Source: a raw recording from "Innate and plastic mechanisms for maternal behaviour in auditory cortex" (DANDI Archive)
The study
Mouse pups away from the nest emit ultrasonic distress calls, and virgin females can learn to retrieve them while co-housed with a mother and litter. The authors imaged calcium in excitatory or inhibitory neurons of the auditory cortex of female mice while playing tones, recorded pup calls, or calls changed in tempo.

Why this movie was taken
It is one of many recordings made before and after co-housing; nobody chose it for what it shows, and it may be uneventful. It is the baseline of a pup-naive virgin female (C57BL/6). Prototypical pup calls, those with the most common interval between syllables, were played; sound times are not stored. Two-photon imaging in vivo of a calcium indicator (type not recorded) in inhibitory neurons; a cell brightens as calcium rises with firing. One grey panel, 0 to 58.11 s, 228 frames about 0.26 s apart, cut from raw frames 728-961 of 1220. A running mean of 7 frames (1.8 s) and spatial smoothing blur brief events; the remaining fine flicker is photon noise. Contrast is fixed; motion and bleaching are not corrected. Scale is not recorded; the picture may be rotated or mirrored.

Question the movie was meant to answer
Do inhibitory neurons in the auditory cortex of a pup-naive female change their calcium signal while prototypical pup calls are played, and if so, which cells and when?

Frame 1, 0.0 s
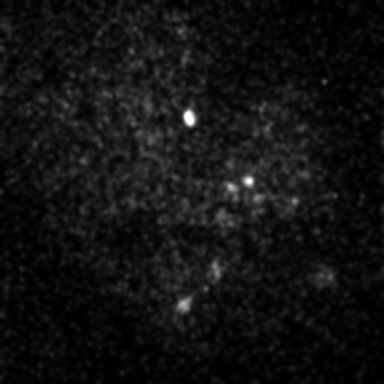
Inhibitory interneurons of the auditory cortex are sparse GABA-releasing cells that shape how strongly, and for how long, neighbouring excitatory neurons respond to sound. Thalamic and local excitatory inputs drive them; when they spike, voltage-gated channels admit calcium, which the indicator reports as brightening that outlasts the spikes. In other work, co-housing with a mother and litter changes how this inhibition responds to pup calls. This pup-naive virgin gives the starting point: do prototypical calls raise or lower calcium in these cells before maternal experience?

At this moment only a handful of labelled structures stand out from a dim, mottled background, which is probably out-of-focus neurites and neuropil plus photon noise. One compact oval body is by far the brightest and is already saturated, so a further rise there could be hidden. A close pair lies some distance from it, an angular, soma-like body with a fainter elongated neighbour lies farther off, and a broad, faint body sits apart, perhaps a soma slightly out of focus. A single frame cannot separate firing from high indicator expression, resting calcium or autofluorescent material; the oval's steady or changing brightness will help decide. Quiet interneurons may be nearly invisible, so other cells could emerge only when active.

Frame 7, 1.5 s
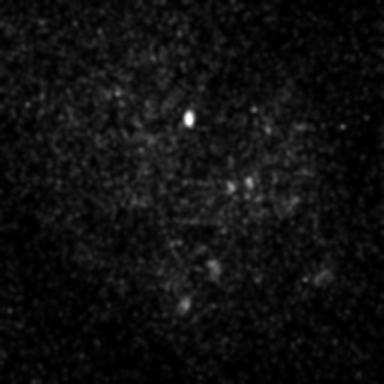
Calcium may be falling across the labelled tissue, as if activity from before the recording's start were being cleared by pumps and exchangers. The mottled neuropil, which here is presumably the crowded axons and dendrites of inhibitory cells because only these carry the indicator, loses about a sixth of its signal in 1.5 s. Over the same time the brighter member of the close pair and the angular body each lose about half of their excess over the surroundings, and the pair's other member and the broad faint body lose about a quarter. The elongated neighbour holds steady.

A decline shared by neuropil and several cell bodies would fit a population leaving a common active state. A small shift of the brain relative to the focal plane could also dim many structures together, and the bright oval becomes slightly more upright. The oval stays saturated, so its calcium remains unreadable. Nothing clearly brightens, and whether a call has just been played is unknown.

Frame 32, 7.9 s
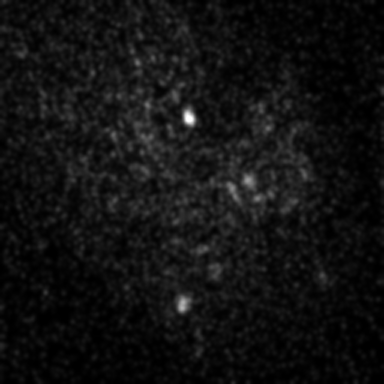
Inhibitory neurites begin to brighten together at the end of this interval: the neuropil gains about 15% between roughly 7 and 7.9 s, and the pair member that nearly vanished near 3 s rises with it. Such a shared gain could be the start of a population rise in calcium, though one second is too short to be sure.

Before that, individual structures drift in different directions. The angular cell brightens unevenly from about 3 s and ends at roughly twice its level at 1.5 s, while its elongated neighbour and the broad faint body lose about half of theirs. Opposite trends argue against bleaching or a uniform loss of light, and could mean that individual interneurons receive different excitation and inhibition.

Tissue movement is a strong alternative for the slow drift. The elongated neighbour becomes a faint ring, one member of the pair ends as a slanted streak, and the oval's outline keeps changing, as if the focal plane were cutting through different parts of these structures. Without sound times, neither the angular cell's slow increase nor the late shared gain can be tied to a call.

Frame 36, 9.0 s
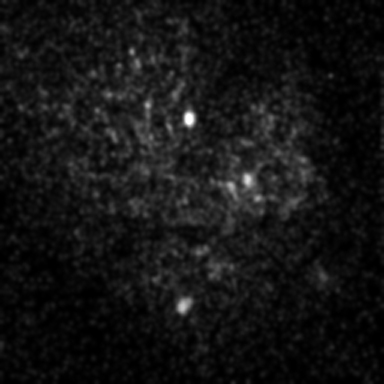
A calcium rise is shared by the inhibitory neuropil and several cells. The neuropil climbs by about a fifth between 7.9 and 9.0 s, to some 35% above its level before 7 s. Within it the compact member of the close pair, the one that nearly vanished earlier, brightens most and gathers into a concentrated spot. Its slanted partner gains too, and the angular cell gains a little. Common drive, from thalamus or local excitatory cells, would recruit many interneurons at once in this way. In another selectively labelled interneuron population, striatal cholinergic cells, the neuropil signal reported collective spiking (PMC6338468). The 1.8 s averaging would stretch even an abrupt onset into such a ramp.

Thin neurites near the oval also become crisper and the oval turns upright, so a change in depth may contribute. It does not readily explain a gain spread through the whole labelled tissue while the dark margins stay dark. This is therefore the first plausible sound response, but with no sound times it cannot yet be tied to a call.

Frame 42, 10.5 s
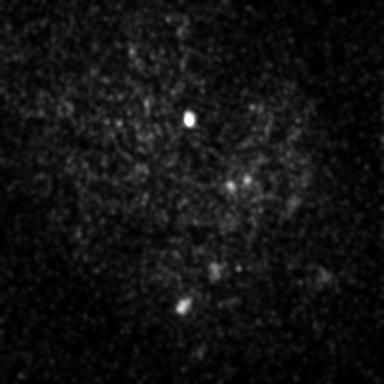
The shared calcium rise reaches its peak at about 9.2 s and then subsides. The neuropil falls back through half of its gain by about 10.5 s, and the compact member of the close pair follows it down, from about 180 to 100 units above its surroundings. This parallel time course fits a brief burst of population activity being cleared by pumps and exchangers.

The cells do not all follow it. The compact member's partner changes from a slanted streak into a rounded spot and keeps gaining slowly, and the angular cell holds the gain it made during the rise. Later or longer firing in these interneurons could explain this, or a slightly different optical slice could, because both also change outline and the elongated neighbour gathers into a more compact body.

The fading of fine neurites near the oval along with the neuropil does not by itself mean lost focus, since neurites carrying less calcium would also lose definition. A response to a call is possible, but a single event without a sound record cannot show it.

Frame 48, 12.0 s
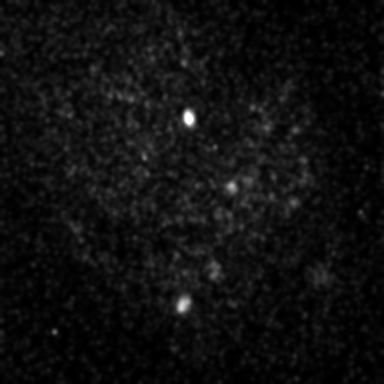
Calcium continues to fall in the inhibitory neuropil, which is back near its resting level by 12.0 s, and in the compact member of the close pair, which fades with it to a diffuse patch. This is the end of the shared rise that peaked near 9.2 s, and pumps and exchangers clearing calcium after a burst would give such a decline.

The compact member's partner and the angular cell behave differently: both reach their highest levels at about 11-11.5 s, when the neuropil has nearly recovered, and then begin to dim or level off. If this is calcium, these interneurons were active later, or for longer, than the population as a whole.

Movement still colours the reading. The angular body becomes a smoother oval, its elongated neighbour breaks up and weakens, and a few puncta sharpen as others disappear. The compact member's fade needs no such explanation, because it tracks the neuropil; the delayed gains are less certain. With no sound times, the event cannot be assigned to a call.

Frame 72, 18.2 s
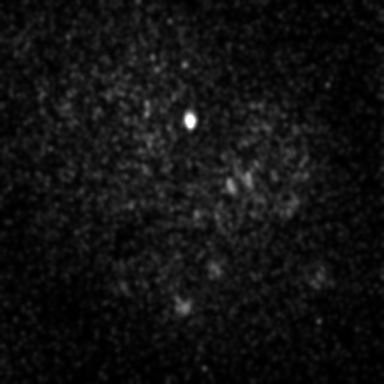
The inhibitory neuropil stays at its resting level until about 17 s and then begins to rise again, by about a tenth by 18.2 s. Both members of the close pair, which had dimmed to faint patches by about 15 s, return with it as parallel streaks. Their joint return could be the start of a second shared rise in calcium, though their common tilt suggests some tissue movement as well.

The angular cell goes the other way. It loses nearly half of its brightness between 12.0 and about 15 s and falls further by 18.2 s, while its elongated neighbour changes much less. Reduced firing, with calcium cleared over seconds, could produce this slow fall after its earlier gain. The cell's smooth oval also breaks into an angular patch, so a different optical slice through it remains possible.

Beyond the pair, a faint ring appears, possibly a soma with indicator excluded from its nucleus. The oval remains saturated. Whether the late rise repeats the event of 9.2 s is not yet clear.

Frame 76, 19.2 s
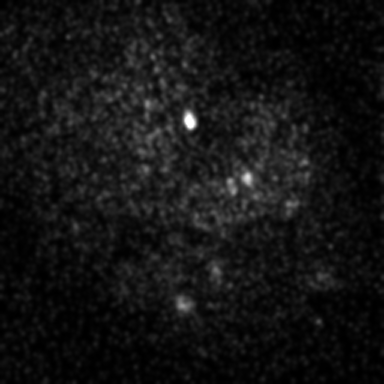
The inhibitory population brightens together a second time. The neuropil gains about a fifth between 18.2 and 19.2 s, and the close pair's farther member, counted from the angular cell, again shows the largest gain, nearly doubling over its surroundings as it gathers from a streak into a compact spot. The same cell led the rise near 9 s, about ten seconds earlier. A repeat with the same leading cell and the same spread through the tissue favours a real calcium event over a chance shift of focus, and it is what a repeated sound would produce; sound times are missing, so this is an inference.

The other cells are less consistent. The farther member's partner dims modestly after a brief gain. The angular cell dips to about 18.7 s and then starts to recover as it becomes rounder. The faint ring beyond the pair shrinks to a partial patch, which weakens its reading as a soma with an unlabelled nucleus. The saturated oval tilts and lengthens, so some movement accompanies the event.

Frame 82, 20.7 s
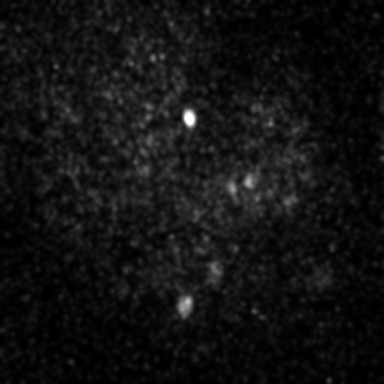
The second shared calcium rise peaks at about 19.7 s and starts to subside. The inhibitory neuropil reaches about 40% above its level before the rise and has lost nearly half of that by 20.7 s, and the close pair's farther member dims with it. Population activity that stops and is followed by calcium clearance would look like this.

The angular cell brightens as the shared rise crests, mostly by about 20.0 s, and keeps its gain while the neuropil fades, much as it did after the first event. Drive that reaches this interneuron later, or firing that lasts longer, could produce the delay. The cell also lengthens from a rounded patch into a larger, uneven body, so another optical slice through its soma could raise the signal too.

The elongated neighbour gains a little, the broad faint body shows no clear change, and the oval shortens and turns more upright. The shared rise is therefore carried by the neuropil and the farther member, with the angular cell a possible later participant.

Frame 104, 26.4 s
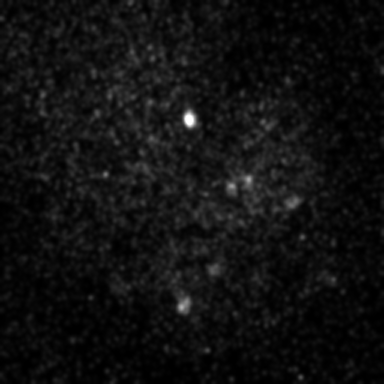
The inhibitory neuropil finishes its second decline within the first second or so and then stays nearly flat to 26.4 s, so the population is quiet between its shared rises. This makes changes in single cells easier to separate from that common signal.

Calcium may be rising in the small patch beyond the close pair, probably the structure that earlier looked like a ring. It is weak until about 23.8 s, then gathers by 26.4 s into a compact, soma-sized body. Its persistence at one place makes a real cell more likely than noise, and this slow gain could be modest firing in one interneuron or a soma drifting into focus.

The angular cell continues its rise to about 22.3 s, dims by about 23.6 s, partly recovers near 24.6 s as a smaller spot, then ends weaker. This stop-start course with changing outline fits shifting optical slices at least as well as calcium clearance. The broad faint body briefly regains definition, then fades after 22.5 s, and the pair's members trade prominence. The oval is still saturated.

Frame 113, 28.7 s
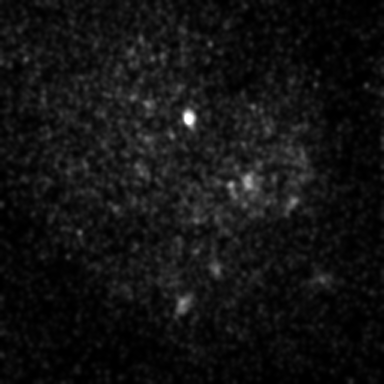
A third shared calcium rise begins at about 27.9 s, again roughly ten seconds after the previous one. The inhibitory neuropil gains about 16% by 28.7 s, and the close pair's farther member, counted from the angular cell, brightens with it as a broader body, as in the two earlier events. Common drive to many inhibitory cells fits this spread and this timing.

From about 27.1 to 28.2 s a faint oblique extension, possibly a proximal dendrite, joins the farther member and then blurs into the brightening neuropil, so part of the cell's apparent gain may come from neurites around it. The nearer partner fades by about 27.1 s and returns only partly, as a thin streak with a small spot at one end.

The patch beyond the pair narrows into a slanted streak but keeps most of its signal. The angular cell dims and slants after 27.9 s, so it does not join the onset. The saturated oval briefly grows a tapered end, and these shape changes mean that some movement accompanies the rise.

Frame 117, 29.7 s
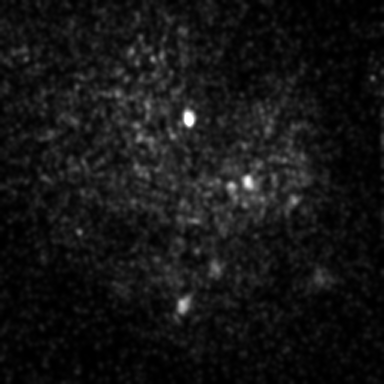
The third shared calcium rise reaches its peak at 29.7 s, with the inhibitory neuropil about a third above its earlier level. The close pair's farther member brightens most and draws in to a compact, soma-like spot, its partner gains as it changes from a thin streak to a rounded spot, and the angular cell develops a brighter core. Common excitatory input to several interneurons and their neurites would produce such a rise.

Sharpening alone is a poor explanation. Peaks near 9.2, 19.7 and 29.7 s are nearly evenly spaced, the gain spreads through the labelled tissue each time, and the farther member leads each time. The crisper texture around the oval is expected when neurites in the focal plane gain calcium. The oval also loses its tapered end, so a little movement may add to the effect.

The elongated neighbour and the broad faint body gain only a little and the patch beyond the pair hardly changes. Such regularity is what calls played at a fixed interval would produce, although sound times are missing.

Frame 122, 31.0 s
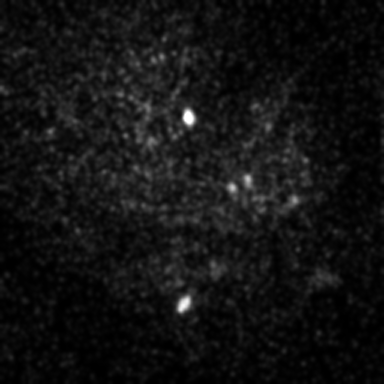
The third shared rise subsides in the inhibitory neuropil, which has lost about half of its gain by 31.0 s, and the close pair's farther member shrinks and dims with it to about its partner's level. Calcium clearance after a brief burst of population activity would give this parallel decline.

The angular cell keeps brightening as the neuropil falls, mostly by about 30.5 s, until its core nears saturation, and the pair's nearer member also holds a small gain. The angular cell stayed bright after the neuropil faded in both earlier events too, so this interneuron may be driven later or fire for longer than the population. The gain cannot be a general increase in light, because the neuropil is dimming.

Refocusing remains a strong alternative for this cell, which condenses into a smooth slanted oval, much as it did near 12.0 s, while its elongated neighbour fades and several small puncta disappear. The farther member is the more secure participant in the shared event; the angular cell's share in it is uncertain.

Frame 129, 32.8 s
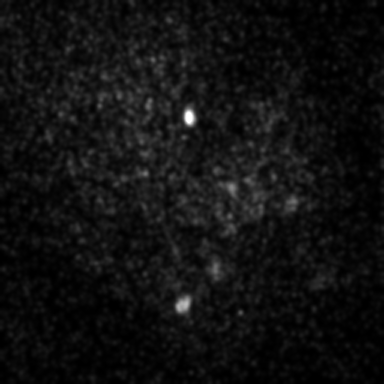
Calcium is probably still clearing from the inhibitory neuropil and the close pair's farther member after the third shared rise. The neuropil approaches its resting level, and the farther member, reduced to about half by 31.7 s, nearly vanishes by 32.8 s. Its fall repeats the one after the first event, so it need not mean that the cell left the focal plane.

The angular cell holds its peak until about 31.5 s and then dims, by about a quarter, as it loses its smooth slanted shape and becomes a rounder, uneven body. Falling firing or a changed optical slice could each account for this.

Some change in imaged depth is likely. The nearer pair member spreads into a diffuse patch, the broad faint body and the neurites near the oval fade, and the elongated neighbour gains definition. From about 32.3 s a thin process appears on the oval-facing side of the angular cell, probably a neurite entering focus, though no connection can be traced.

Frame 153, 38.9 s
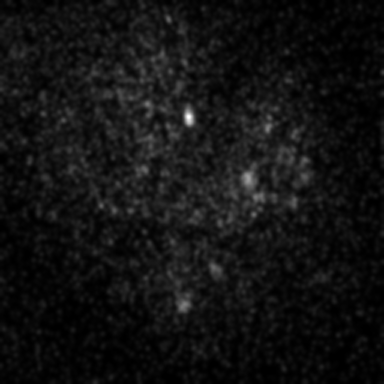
A fourth shared calcium rise begins at about 38 s, close to ten seconds after the third. The inhibitory neuropil, flat since about 34 s, gains about a fifth by 38.9 s, and the close pair's farther member brightens sharply with it into a broad, soma-like body. The neuropil and this cell again rise together.

The preceding five seconds are dominated by something else, probably a lasting change in imaged depth. The nearer pair member condenses into a spot at about 33.8-34.8 s, then fades and is lost by about 37.6 s. The bright oval drops below saturation from about 35.1 s and narrows, the angular cell fades without recovering, the broad faint body largely disappears, and new patches appear beyond the pair. The farther member's slow return from about 35 s, before the neuropil moves, fits this shift. Shared inhibition could dim several cells, but would not readily reshape them or reveal others.

Because the oval's peak is now mostly readable, it can serve as a check: it shows no matching rise as the neuropil and farther member begin to brighten.

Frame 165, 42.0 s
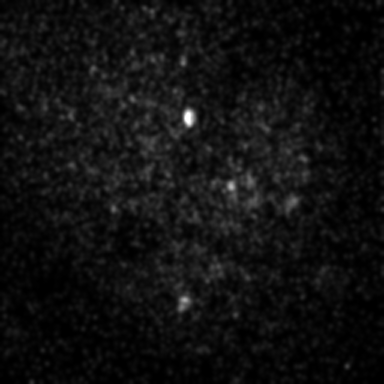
The fourth shared calcium rise peaks at about 39.7 s, about a third above rest in the inhibitory neuropil, and has faded by 42.0 s. The close pair's farther member peaks and falls with it, ending as a faint patch. The oval is mostly below saturation during this peak, and it neither brightens nor changes much in outline as the neuropil and farther member crest. A change of focus large enough to raise them should have altered the oval too, so this event is the clearest evidence that the shared rises are changes in calcium.

The imaged depth then probably returns toward its earlier level. The oval dims to its weakest at about 40.4 s, then brightens steadily and regains its broad, saturated form by 42.0 s. The pair's nearer member reappears from about 40 s and ends as a compact spot, which could be delayed firing or the same return of focus.

The elongated neighbour dissolves into the dimming neuropil, and the patch beyond the pair gains a little. The angular cell barely changes, so it does not join this event.

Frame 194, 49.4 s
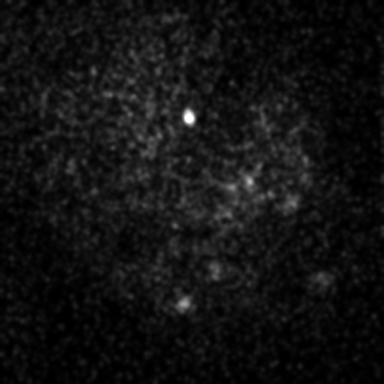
A fifth shared calcium rise begins at about 48.2 s, again about ten seconds after the one before. The inhibitory neuropil, flat from about 43 to 48 s, gains about a fifth by 49.4 s, and the close pair's farther member becomes a compact bright spot with it. Thin processes, probably neurites, appear beside the pair, as expected when calcium rises in neurites as well as somata, though a sharper focus would help to reveal them.

The angular cell, quiet through most of the interval, gains a brighter core at the end and the broad faint body regains definition, so both may share in the rise. The pair's nearer member wavers and ends as a diffuse streak.

Between the events the changes are local and look like shifting depth. The oval falls below saturation at about 43.0 s and recovers over several seconds, so the return of depth proposed at 42.0 s was not stable. The farther member strengthens weakly near 44.5 s and almost disappears near 46 s without any matching change in the neuropil.

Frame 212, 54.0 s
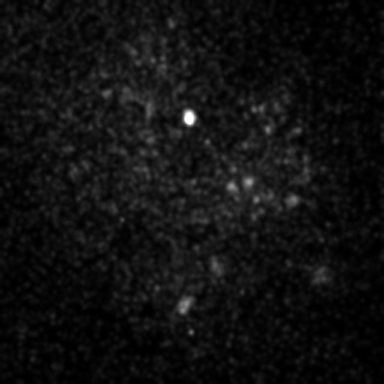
The fifth shared calcium rise peaks at about 50.4 s, about 30% above rest in the inhibitory neuropil, and then clears over two to three seconds. The close pair's farther member stays bright until about 50.7 s and fades to a diffuse patch by 52.5 s. The angular cell and the broad faint body also reach brief maxima at about 50-50.7 s and fall back, so this event involves more of the visible cells than the fourth. Five rises of similar size, about ten seconds apart, show little adaptation in the population.

The pair's nearer member brightens later, outshining the farther one from about 51 to 53 s. A similar lag followed earlier rises, so this interneuron may fire later than the population.

Movement also contributes. The elongated neighbour and the patch beyond the pair weaken around 51.7 s, when the saturated oval tilts and lengthens, and both regain definition as it turns upright. By 54.0 s the neuropil is near rest although puncta close to the pair are crisp, which separates its brightness from sharpness of focus and favours reduced activity in neurites.

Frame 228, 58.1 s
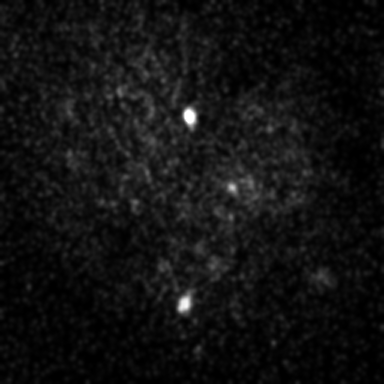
Calcium may be rising in the angular cell, in one of its strongest gains of the movie. It is rounded and dim until about 56.8 s, then brightens quickly into a compact slanted body with a near-saturated core at 58.1 s. Faint processes, possibly proximal dendrites, appear on its oval-facing side, and firing could raise calcium in soma and dendrites together.

A different optical slice fits equally well or better. The cell's gain at 31.0 s came with the same slanted shape and a fading elongated neighbour, and that neighbour again becomes diffuse. The patch beyond the pair and a small punctum beside the angular cell disappear, the oval grows a tapered end, and other fine neurites sharpen.

This gain also lies outside the repeated pattern. The inhibitory neuropil climbs only modestly from about 56 s, earlier than the ten-second spacing would predict, and the pair's farther member, bright in all five shared rises, dissolves while the nearer one brightens. The angular cell's change is therefore probably local. The shared rises in neuropil and farther member remain the better candidates for a call response, though no sound record confirms them.

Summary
Inhibitory interneurons of the auditory cortex release GABA and limit how strongly and how long excitatory neurons respond to sound. Their spikes admit calcium, which brightens the indicator until pumps and exchangers clear it.

In this pup-naive female, the inhibitory neuropil brightened five times at nearly even spacing, peaking near 9.2, 19.7, 29.7, 39.7 and 50.4 s. Each rise was 31-41% above rest, began about 1.5-2 s before its peak and was over within a few seconds. The close pair's farther member rose and fell with every one. The nearer member often brightened one to two seconds later, and the angular cell gained and stayed bright after the first three, gained briefly at the fifth and did not join the fourth. The oval stayed saturated except at about 35-41 s and 43-44.5 s.

Between events, brightness often changed together with outline, so shifts in imaged depth probably explain much of the remaining change, including the loss of the nearer member near 37.6 s.

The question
Inhibitory neurons here probably do respond to prototypical pup calls before maternal experience. The response is clearest in the neuropil, which here is presumably axons and dendrites of many inhibitory cells, and in the pair's farther member, with rises starting near 7.4, 17.7, 27.9, 38.1 and 48.4 s. The spacing, about 10.2 s, is what a fixed interval between calls would give. Separate tissue regions rose together while the dark margin did not, and in the fourth event the mostly unsaturated oval did not brighten, which argues against a change of light or focus. Sound times are missing, so locking to calls is inferred, not shown. Movement or arousal repeating on the same schedule, or vasomotion, which occurs near 0.1 Hz (PMC7758068), remains possible; brief pulses with flat gaps and a large gain in one cell fit vasomotion poorly. Averaging blurs latency by up to about a second, and a rise in the saturated oval could be hidden.

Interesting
1. The five neuropil rises keep similar size, so the population adapts little over this minute. In striatal cholinergic interneurons, neuropil reports collective spiking (PMC6338468); the same is likely but untested here. Confidence in a shared calcium event is high, in call locking moderate. Aligning the full recording to logged call times, with a calcium-independent label, would test it.

2. The angular cell peaks late, near 11.5, 22 and 31 s, and again at 58.1 s outside the pattern. It could be a later-driven interneuron, or a cell moving through the focal plane, since its outline changes each time. Confidence is low. Faster, motion-corrected volumetric imaging would separate these.

3. The oval outshines every other structure for most of the movie and does not follow the fourth rise. It could be an unresponsive, over-expressing or unhealthy interneuron, or autofluorescent material; I cannot choose. Lower gain, spectral imaging or a targeted recording would tell.

